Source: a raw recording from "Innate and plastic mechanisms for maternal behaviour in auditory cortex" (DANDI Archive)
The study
Isolated mouse pups emit ultrasonic distress calls, and virgin females can learn to retrieve them while co-housed with a mother and litter. The authors imaged excitatory or inhibitory neurons in the auditory cortex of female mice during tones, recorded pup calls and calls morphed faster or slower, to ask how much call sensitivity is innate and how pup experience and oxytocin shape it.

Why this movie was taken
It is one of many recordings made at stages of co-housing, with retrieval tested every 12 h. Mouse NV43 (C57BL/6 virgin, still classed as naive) was imaged in vivo 24 h before she first retrieved pups. Prototypical calls (the most common interval between syllables) were played; sound times are not stored. One grey panel: two-photon imaging of a calcium indicator (type not recorded) in excitatory neurons; a cell brightens as calcium rises with firing. About 3.9 frames per s; 59 s excerpt, raw frames 82-315 of 1220. Three-frame running mean (0.8 s) and slight smoothing blur brief events; fixed contrast, gamma 0.7. Motion and bleaching not corrected; scale not recorded; view may be rotated or mirrored. Not chosen for its content, so it may be uneventful.

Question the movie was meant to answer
Which excitatory neurons, if any, change their calcium signal while prototypical calls are played, and when?

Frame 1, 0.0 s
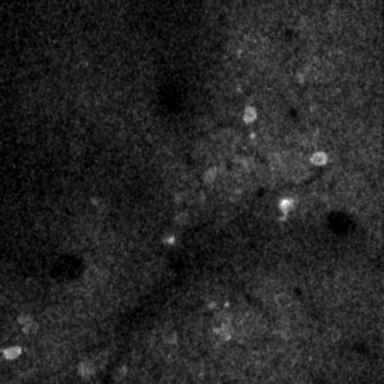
This is a patch of auditory cortex in a living virgin mouse, where excitatory neurons receive sound-driven input from the thalamus and from each other while local inhibitory cells limit how many fire. Spikes open voltage-gated calcium channels, and the indicator reports the resulting calcium, typically rising quickly and decaying over about a second or more. Prototypical pup calls should therefore appear as transient brightening in whichever cells they drive, a day before this female first retrieves a pup.

At the start, most of the labelled population sits near a low calcium signal: many somata barely stand out from the surrounding neuropil, the mesh of dendrites and axons. A few are much brighter. Two have paler centres, as expected when the indicator is kept out of the nucleus. The brightest, in the close-up, has a short curved process, probably a proximal neurite; its glow could mean recent firing, high resting calcium or simply strong expression, and one frame cannot separate these. The dark round gaps and oblique band are probably blood vessels, which hold no indicator and can shade tissue beneath them. Because sound times are missing, any later rise can show activity but cannot by itself be assigned to a call.

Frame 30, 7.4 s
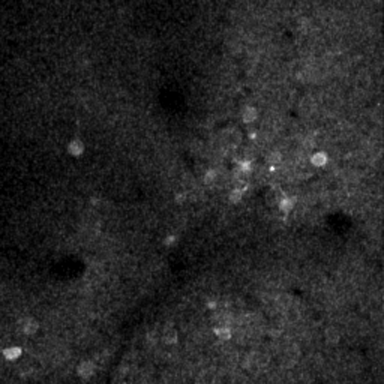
Different excitatory neurons raise calcium at different moments, so firing here looks sparse and staggered rather than one population-wide volley. The strongest early event is at the near edge of the field, where a soma more than doubles its signal between 1.0 and 1.8 s, holds that level to about 3 s and then declines over several seconds, fitting a strong burst or sustained spiking. A central cell rises almost with it, peaks near 2.0 s and stays elevated, probably from repeated spiking. A small body across the dark band flares at 2.8-3.3 s.

A neuron across the field, nearly invisible earlier, lights up by 6.1 s along with a thin process, then its process fades first while the soma stays bright. Thin neurites probably clear calcium faster because of their high surface-to-volume ratio, though slight focus drift could also hide one.

By 7.4 s, several neighbours rise close together: the ring-shaped cell regains signal, a cell below the central one appears with a short process, and a tiny spot, perhaps a dendrite or bouton, flares. Shared input could explain this cluster, but no call can be assigned to it. The initially brightest cell has dimmed since 1.3 s, so strong expression alone does not explain its early glow; decaying calcium probably contributed.

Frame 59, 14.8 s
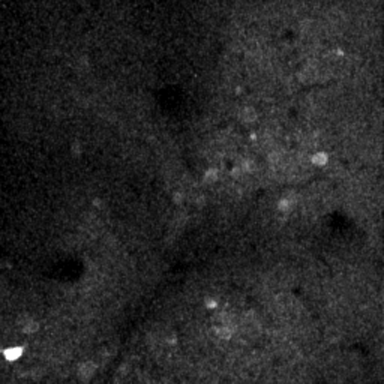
Activity passes from one small set of excitatory neurons to another, with no rise shared across the field. The isolated cell that lit up at 6.1 s has lost most of its signal by 8.7 s, while the cell below the central one peaks and then fades, consistent with calcium being pumped out after brief firing.

Also at 8.7 s, several bright puncta and thin neurite segments appear together in neuropil beyond the dark band. They are mostly gone by 10.0 s, so they are probably stretches of one or a few active neurites whose somata lie outside the plane, though a brief focus shift is possible.

The process-bearing neuron beside a vessel then rises, peaks near 11.3 s and decays over seconds. A small cell across the band flares at 12.3 s, and the cell at the field's edge jumps at 13.6 s and stays high, suggesting a burst or continued spiking. This staggering could reflect ongoing activity or different call responses; without sound times, neither can be chosen.

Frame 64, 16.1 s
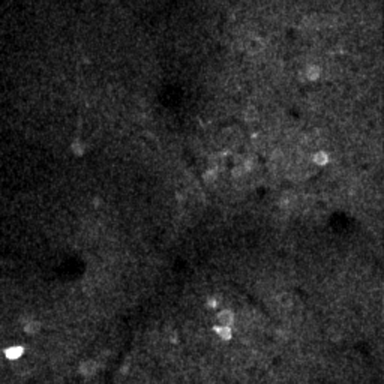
Firing passes to a new local pair of excitatory neurons beyond the dark band. One soma, only faint at 14.8 s, brightens abruptly by 15.1 s along with a short proximal process, peaks near 15.4-15.6 s and begins to dim by 16.1 s. That steep rise and slower fall fit a brief burst followed by calcium clearance. Its ring-shaped neighbour rises more gradually, standing out by 15.9 s; shared input or a connection between them is possible, but adjacency proves neither.

Meanwhile the cell on the near side of the band loses most of its signal by 15.6 s, while the edge cell stays high, probably through continued spiking.

By 16.1 s, two distant somata have brightened, one with a faint long neurite, and scattered neurite segments appear. This could be a loosely synchronous response, but vessel outlines change and the ring-shaped cell looks more hollow, so slight focus drift may contribute.

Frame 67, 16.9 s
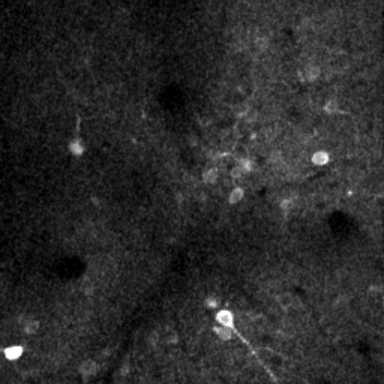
Several excitatory neurons now raise calcium within less than a second, and the neuropil around them brightens too, so this is the closest thing so far to a population response. The ring-shaped cell beyond the dark band, which had been climbing slowly, jumps by 16.6 s and is brighter still at 16.9 s, while its partner keeps fading, so the pair is firing in sequence. A long, beaded process lights up with the ring-shaped cell, all along its visible length. That suggests spikes opening calcium channels along a dendrite or axon, too quickly for this frame rate to show their spread.

Across the band, an oval soma emerges at 16.4 s with a fine process, a triangular cell appears from 16.6 s, and the distant cell with the neurite brightens steadily. Another ring-shaped cell brightens and fills in. Over the same second, background neuropil rises by about a tenth or more on the far side of the band but hardly at all near the edge closest to the band's lower end. Neuropil signal pools many axons and dendrites [PMC5519560], so a shared input probably reached much of this patch; the uneven spread, and one distant soma that fades meanwhile, argue against uniform brightening. A call, a change in arousal or spontaneous activity could each supply that input.

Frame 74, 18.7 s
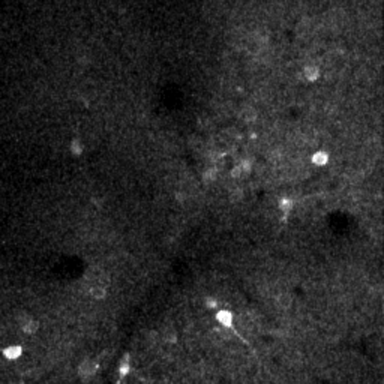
The small group that rose together is dispersing, and calcium climbs in a different set of excitatory neurons. The ring-shaped cell beyond the dark band stays very bright at 18.7 s, probably from continued spiking or slow somatic clearance. Its long process dims from about 17.4 s while its partner nearly vanishes, again fitting faster calcium clearance in thin neurites. The cell's paler centre has filled in, through saturation, a focus shift or calcium signal above and below the nucleus.

The oval soma fades by 17.9 s, and the distant cell with the neurite declines more gradually. The triangular cell peaks near 17.2 s and loses most of its rise within about 0.7 s, then keeps a faint remainder at 18.7 s; that fast fall and slow tail fit calcium clearance after a brief burst, with slight focus drift still possible.

From 18.2 s, a cell beside the dark band brightens with a short process, as does a neuron near a vessel, which shows two neurites by 18.7 s. The distant soma that had faded at 16.9 s rises again, so it has probably fired a second burst. This may be a second loosely grouped response, unassignable to a call.

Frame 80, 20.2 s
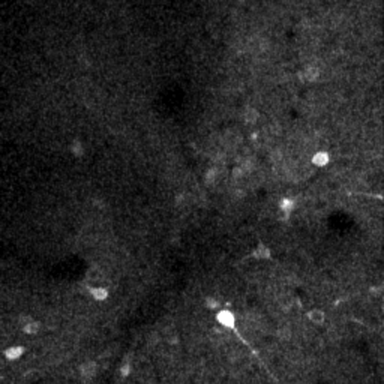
A new subset of excitatory neurons rises in two steps, and the long-active cell beyond the dark band appears to fire again. A ring-shaped soma beside a vessel across the band, a triangular cell and a small hollow cell all gain a little signal from about 18.4 s, hold it, then climb steeply together from 19.5-19.7 s and peak by 20.2 s. Matching two-step rises in separated cells point to shared input, possibly a call, while the edge cell, the cell beside the band and a distant soma dim. Focus drift may add a little, but it would not easily give several cells the same time course.

The long-active cell's process, dim through 19.5 s, strengthens at 20.0 s and is visible far from the soma by 20.2 s. Thin neurites have cleared quickly here, so this probably reports fresh spikes. One far bead sits where a punctum flared at 8.7 s with this cell quiet, so it may belong to a neurite crossing the process.

The two-neurite cell keeps its somatic signal as its long neurite fades nearby and an aligned segment brightens farther out. That segment rises with the new subset rather than with this soma, so it is probably a separate neurite; calcium spreading along the first would not normally be this slow.

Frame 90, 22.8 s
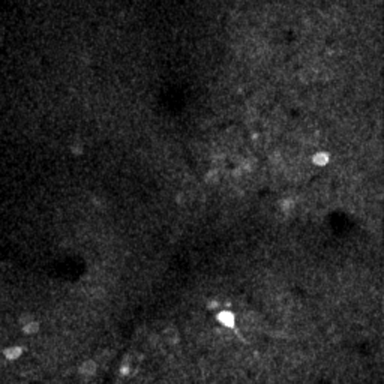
The loosely grouped activity peaks and then subsides, leaving most excitatory neurons near low calcium by 22.8 s. At 20.7-21.0 s, several neurite segments around the small hollow cell, a punctum beside the compact body and a bead on the long-active cell's process flare and fade together. The same segments, punctum and bead flared together at 8.7 s, when the long-active cell was quiet. The bead is therefore probably not that cell's own, but part of a separate arbor, most simply one neuron's axon or dendrites dipping in and out of the imaged plane. The long-active cell's process brightens between soma and bead as well, so it probably does spike again now.

The cell beside the band rebounds after dimming, probably from new spikes, and fine neurites among the central cells glow around 21.0-21.5 s. The two-neurite cell, the triangular cell and the soma beside the vessel across the band then fade over one to two seconds, as expected when calcium is pumped out after firing.

The long-active cell's process loses signal from its far end toward the soma, probably because thinner distal stretches clear calcium faster, though a tilted plane could look similar. Its soma stays saturated, which would hide a moderate decline. The ring-shaped soma near the far edge stays bright until about 22 s and then begins to dim.

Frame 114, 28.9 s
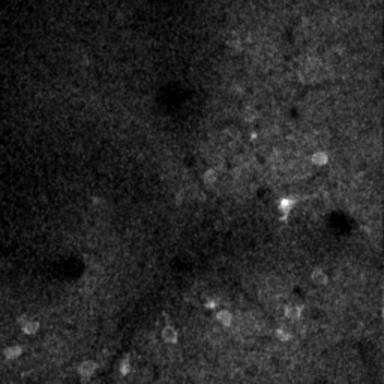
The long-active excitatory neuron beyond the dark band finally stops firing, or nearly so, and clears its calcium. Its process lengthens once more near 23.6 s while the soma is still saturated, so it probably spikes briefly again. The soma then loses half of its rise by about 25.6 s and three quarters by 26.9 s, and is close to its starting level by 28.9 s. Its process shortens by 24.8 s and is gone by 25.9 s, again ahead of the soma. So its long brightness reflected sustained activity rather than strong expression.

Meanwhile the process-bearing cell on the opposite side of the band, near the round vessel, fires repeatedly: it rises by 23.8 s, decays by 25.9 s, rebounds by 26.9 s and is brighter again at 28.9 s with its neurites lit. A soma alongside the band near the field's edge flares by 24.8 s and decays over the next few seconds.

At 28.9 s, several ring-shaped somata beyond the band brighten in the same frame after staying flat until 28.7 s. So abrupt a joint onset suggests shared input, possibly a call; vessel outlines stay much the same, so focus drift is a weaker explanation.

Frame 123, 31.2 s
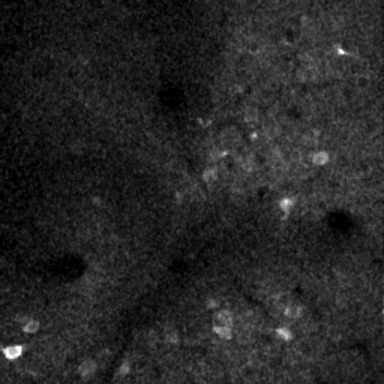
A local group of excitatory neurons beyond the dark band fires almost at once, the most synchronous event so far. Two neighbouring somata rise five- to sevenfold, are brightest at 29.4-29.7 s and decay over the next 1.5 s, the upper one faster; the lower shows a small second rise near 30.5 s. Two fainter ring-shaped somata, one farther along this side and one closer to the band, start in the same frame and peak at 29.4 s. The neuropil around them rises by nearly a third over the same second, with a smaller rise elsewhere, and beaded neurites light up across the band. The rings therefore probably report small bursts rather than focus drift, and shared input to this side of the patch is the best explanation. The averaging hides which cell fired first.

Activity then passes elsewhere. A soma touching another ring-shaped cell brightens abruptly by 30.2 s and fades by 31.2 s. A small distant body with a thin process, perhaps the edge of an out-of-plane cell, lights up from 30.5 s. A soma at the near edge jumps to saturation between 30.7 and 31.2 s, while the process-bearing cell by the vessel declines. Successive calls or ongoing activity could produce this sequence.

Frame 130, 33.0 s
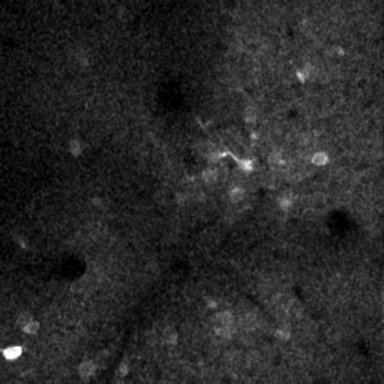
A central excitatory neuron and several others begin firing within about half a second, while the previous group clears its calcium. The central soma is indistinct until 32.3 s, emerges at 32.5 s, and by 33.0 s is bright along with a bent process, probably a dendrite. That process reaches a spot that was already glowing at 31.2 s and peaked near 31.7 s together with a V-shaped neurite farther out, while this soma was silent. The spot therefore probably belongs to a separate neurite crossing the process, although it brightens again as the central cell fires. Its earlier glow does not show that activity started in the dendrite, and averaging smears the onset.

A small elongated cell body toward the distant process-bearing one rises from 32.5 s, and a soma below the central neuron follows by 32.8-33.0 s. Shared input, possibly a call, could recruit them; crisper rings elsewhere suggest slight focus drift contributes.

Meanwhile the pair beyond the band, the cell by the vessel and the small distant body fade, consistent with calcium clearance. The near-edge soma stays saturated, so continued spiking and slow decay cannot be separated.

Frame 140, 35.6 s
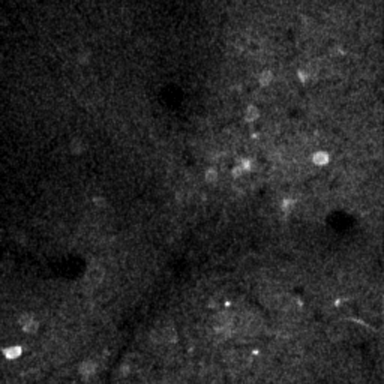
Firing moves through a local group of excitatory neurons as the central cell recovers. The spot beside its bent process has lost most of its rise by 33.8 s, while the process itself stays strong until about 34 s and fades by 34.8 s; the soma dims more slowly. These different decays fit a separate neurite crossing the process better than one continuous dendrite. A ring-shaped neighbour rises from 33.5 s and peaks near 34.3 s. An oval soma beyond it appears by 34.0 s, peaks around 34.6 s and then declines. This stagger could be a chain of connected cells or different response delays, and neither can be tested here.

A ring-shaped cell near the round vessel brightens steadily and fills in by 35.6 s, fitting repeated spiking, with some focus drift possible. Beyond the band, puncta and thin neurite segments light up together from 34.8 s, in the same positions as at 8.7 and 20.8 s. This third joint flare makes a single arbor, firing as one cell with its soma out of view, the simplest explanation; the long-active cell stays quiet here, so the bead lying on its process belongs to that arbor too. The near-edge soma has lost roughly a third of its signal gain.

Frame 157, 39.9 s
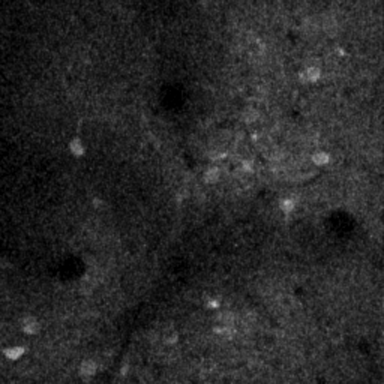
The neurite activity beyond the dark band ends quickly, and a brief group response follows before firing becomes scattered again. Most puncta and the long segment fade by 36.4 s, fitting rapid calcium clearance from thin neurites. Around 36.9-37.1 s the neuropil brightens by about a tenth on both sides of the band, and two small bodies start in step with it. One, probably somatic and beside the most persistent punctum, rises by 37.1 s, peaks near 37.6 s and decays over two seconds. The distant body flares with its process, peaking at 37.9 s, and has lost most of its rise by 39.2 s. Shared input, possibly a call, could drive both.

The process-bearing cell near the round vessel dips, then rebounds from 38.4 s with its neurites lit at 39.2 s, so it has probably spiked again. The ring-shaped neighbour and the near-edge soma decline slowly, favouring clearance with little new firing.

By 39.9 s, an isolated soma across the field has lit up with a fine process, and a distant ring-shaped soma rises with it. The same two rose together near 16 s, so they may share an input, though a shifting dark streak suggests focus drift may contribute to the second.

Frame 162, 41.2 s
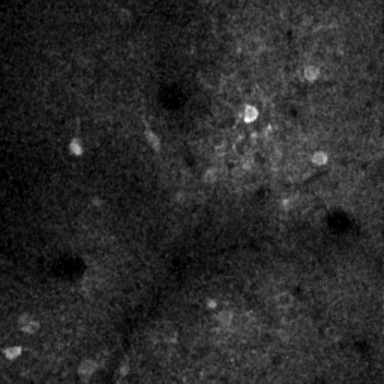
Excitatory neurons fire one after another here, each about half a second behind the last. The isolated soma leads: by 40.2-40.5 s its stem and two diverging branches light up together, so this is probably a forked dendrite filled with calcium by spikes travelling back from the soma. The branches fade by 41.0 s while the soma stays bright, again fitting faster clearance in thin neurites.

A ring-shaped neuron across the field, barely visible at 40.2 s, jumps by 40.5 s, brightens further and holds through 41.2 s, suggesting a strong burst or continued spiking. Its pale centre persists, as expected of an indicator kept out of the nucleus. An elongated soma between these two then rises from 41.0 s. Successive inputs, perhaps call syllables, or ongoing activity could produce this order.

Puncta beside the ring-shaped cell appear from 41.0 s, either active neurites or structures revealed by focus drift, since a nearby dark streak sharpens too. The process-bearing cell near the vessel clears its calcium.

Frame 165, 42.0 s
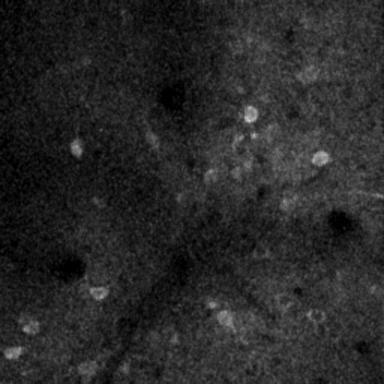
The excitatory neurons that fired in sequence are now recovering as a subset seen earlier fires again. The elongated soma is brightest around 41.5 s and clearly fading by 42.0 s, so it probably fired only briefly. The strongly active ring-shaped neuron also dims steadily, suggesting that its burst has ended and calcium is being cleared.

Near the dark vessel beside the oblique band, a hollow soma is absent at 41.2 s, faint by 41.7 s and bright by 42.0 s, fitting a new burst. A thin ring-shaped cell across the band and a long neurite at the field's edge rise in the same half second, with a faint triangular cell. All four had also risen together near 20 s. The long-active cell beyond the band, which refired then, climbs modestly again from 41.5 s. The cell near the round vessel, bright at 20 s, stays quiet here, so the edge neurite is probably not its own.

Repeated joint firing suggests a small ensemble with common input or mutual connections, whether recruited by a call or spontaneously. Focus drift returning the same plane is less likely, because the fixed vessel pattern is no more alike at these two times than at others. The averaging hides their exact order.

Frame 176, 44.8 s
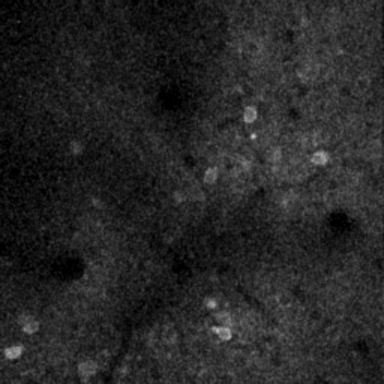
Most of the scattered subset active at 42.0 s now clears its calcium, and firing becomes sparser until one new excitatory neuron responds. The thin ring-shaped cell and the long edge neurite peak near 42.2 s and have lost most of their rise by 43.0 s, as expected of brief firing, fastest where the compartment is thin. The hollow soma near the vessel clears more slowly, reaching half of its rise at about 43.5 s and nearing its starting level by 44.8 s. The isolated soma and the strongly active ring-shaped neuron decline more gradually still.

A spot on the edge of a central soma flares at 42.8-43.5 s and is gone by 44.3 s, while the soma itself hardly changes; it is probably a crossing neurite or a local dendritic signal rather than that cell spiking. The near-edge soma rises modestly at 43.0 s and decays, fitting a few spikes.

Across the band, a soma abutting the fading one emerges by 44.3 s and is bright by 44.8 s with a short process, while the small body nearby regains signal. Their fading neighbour argues against a uniform brightening; shared input, possibly a call, or spontaneous firing could explain the rise.

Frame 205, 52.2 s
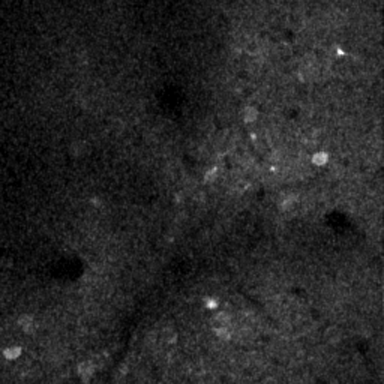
Firing now concentrates in a few excitatory neurons that respond repeatedly, while those active around 41 s return toward low calcium. The small body across the band rises strongly by 46.1 s, dips at 48.6 s, rebounds by 49.7-50.9 s and declines by 52.2 s, fitting renewed spiking before its calcium has cleared. The soma beside it has dimmed by 46.1 s, then brightens at 47.4 and 50.9 s, probably in separate brief bursts. Their differing time courses argue against a shared brightness change, though focus jitter could contribute.

The isolated soma fades by 47.4 s, as does most of the signal in the strongly active ring-shaped neuron. A small spot beside the central cell flares at 48.6 s; another spot and several short neurite segments follow at 49.7 s and weaken by 52.2 s. These are probably active neurites from out-of-plane cells.

The distant body flares again with its process at 52.2 s. Calls or spontaneous activity could explain these recurrences.

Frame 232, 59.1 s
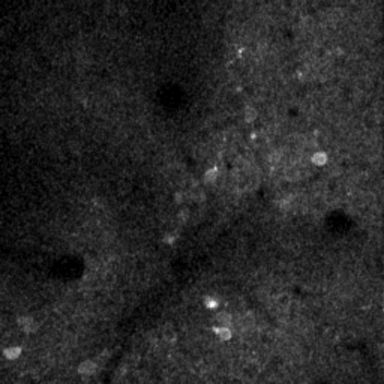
Firing stays sparse to the end of the excerpt, passing between a few excitatory neurons that spike briefly and often repeatedly. The soma and short process near the compact bright body beyond the dark band begin to rise by 55.0 s, climb steeply from 56.1 s, peak near 56.6 s and lose half of their signal by 57.9 s, fitting a burst followed by calcium clearance; a smaller rise follows by 58.9 s, probably renewed spiking. The compact body drifts up by about two fifths between 55.6 and 57.6 s with no matching burst, so the two neighbours are not simply sharing a brightness shift. The distant body, dim by 53.3 s, flares again at 56.3-56.8 s, and its renewed decay confirms short, repeated events.

A small soma along the band's near side fires at 55.3 s and again at 57.9 s. At the second of these, the spot on the central cell's edge also flares, far more strongly than the soma it touches. Shared input could link them. A separate small spot, bright from 54.5 to 55.8 s and again at 57.3 s, fades by 59.1 s as new puncta appear far across the field, probably different active neurites.

The movie therefore shows which neurons were active, but without sound times cannot show which responded to calls.

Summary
Excitatory neurons in this patch of auditory cortex receive thalamic and local input, while inhibition normally limits how many fire. Spiking admits calcium, which the cells then clear, so each burst appears as a fast rise and slower decay.

Activity in somata was sparse and passed between small subsets, but some of it rode on wider events. At 16.4-17.0 s neuropil brightened over much of the field as a ring-shaped neuron beyond the dark band lit up with its long process. That cell stayed bright until about 24 s, apparently spiking again near 20 s, and had lost three quarters of its rise by 26.9 s. At 28.9-29.7 s four somata beyond the band and the neuropil around them rose together, the sharpest group event. Smaller neuropil rises came near 37 and 40-41 s. A central cell fired with its bent process at 32.5-33.0 s, and three cells rose in turn at 39.9-41.2 s. From 43 s, activity mostly concentrated in a few cells that brightened repeatedly. Lateral movement was negligible; slight focus drift may contribute to some faint outlines, most plausibly near 40 s.

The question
The movie answers this partly. It shows which excitatory neurons changed calcium and when, but not which changes were driven by calls. The clearest are the ring-shaped cell with the long process (16.6-26.9 s), the group of four (28.9-31.2 s), the isolated soma with forked branches (from 39.9 s) and the ring-shaped neuron across the field (from 40.5 s). The 16.9 and 41.2 s frames, compared with 0.0 and 59.1 s, show this best. Grouped rises fit shared input, possibly calls, but spontaneous activity or arousal are equally possible without sound times. Nor would an absent repeat rule calls out, because the same sound can activate differing ensembles in auditory cortex [PMC12685297]. One excerpt cannot test learning.

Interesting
1. Separate puncta and neurite segments beyond the band flared together three times (8.9, 20.8 and 35.6 s), always in the same places, and did so again in another recording of this field. They are probably one neuron's arbor crossing the plane; one of its beads lies on the long-active cell's process and could be mistaken for it. I am confident that they fire together, moderately confident that they are one cell. A depth stack or single-cell labelling would settle it.

2. A hollow soma by a vessel, a thin ring-shaped cell, a triangular cell and an edge neurite rose together near 20 s and again near 42 s. This could be a small ensemble with shared input. The recurrence is fairly certain, and the fixed vessel pattern gives no sign of a returning focal plane; the mechanism is a guess. Aligning many repeats to stored sound times, then stimulating one member while recording the others, could test it.

3. Thin neurites lose signal before their somata: the long process was gone by 25.9 s, ahead of its soma, and the isolated cell's branches faded within a second. In other work, somatic calcium is estimated to decay more slowly than that in a nearby dendrite because the cell body has a larger volume [PMC6664352]. I am fairly confident in the pattern, but less so in the cause, because somatic saturation and focal tilt interfere. Fast volumetric imaging of triggered spikes could test it.

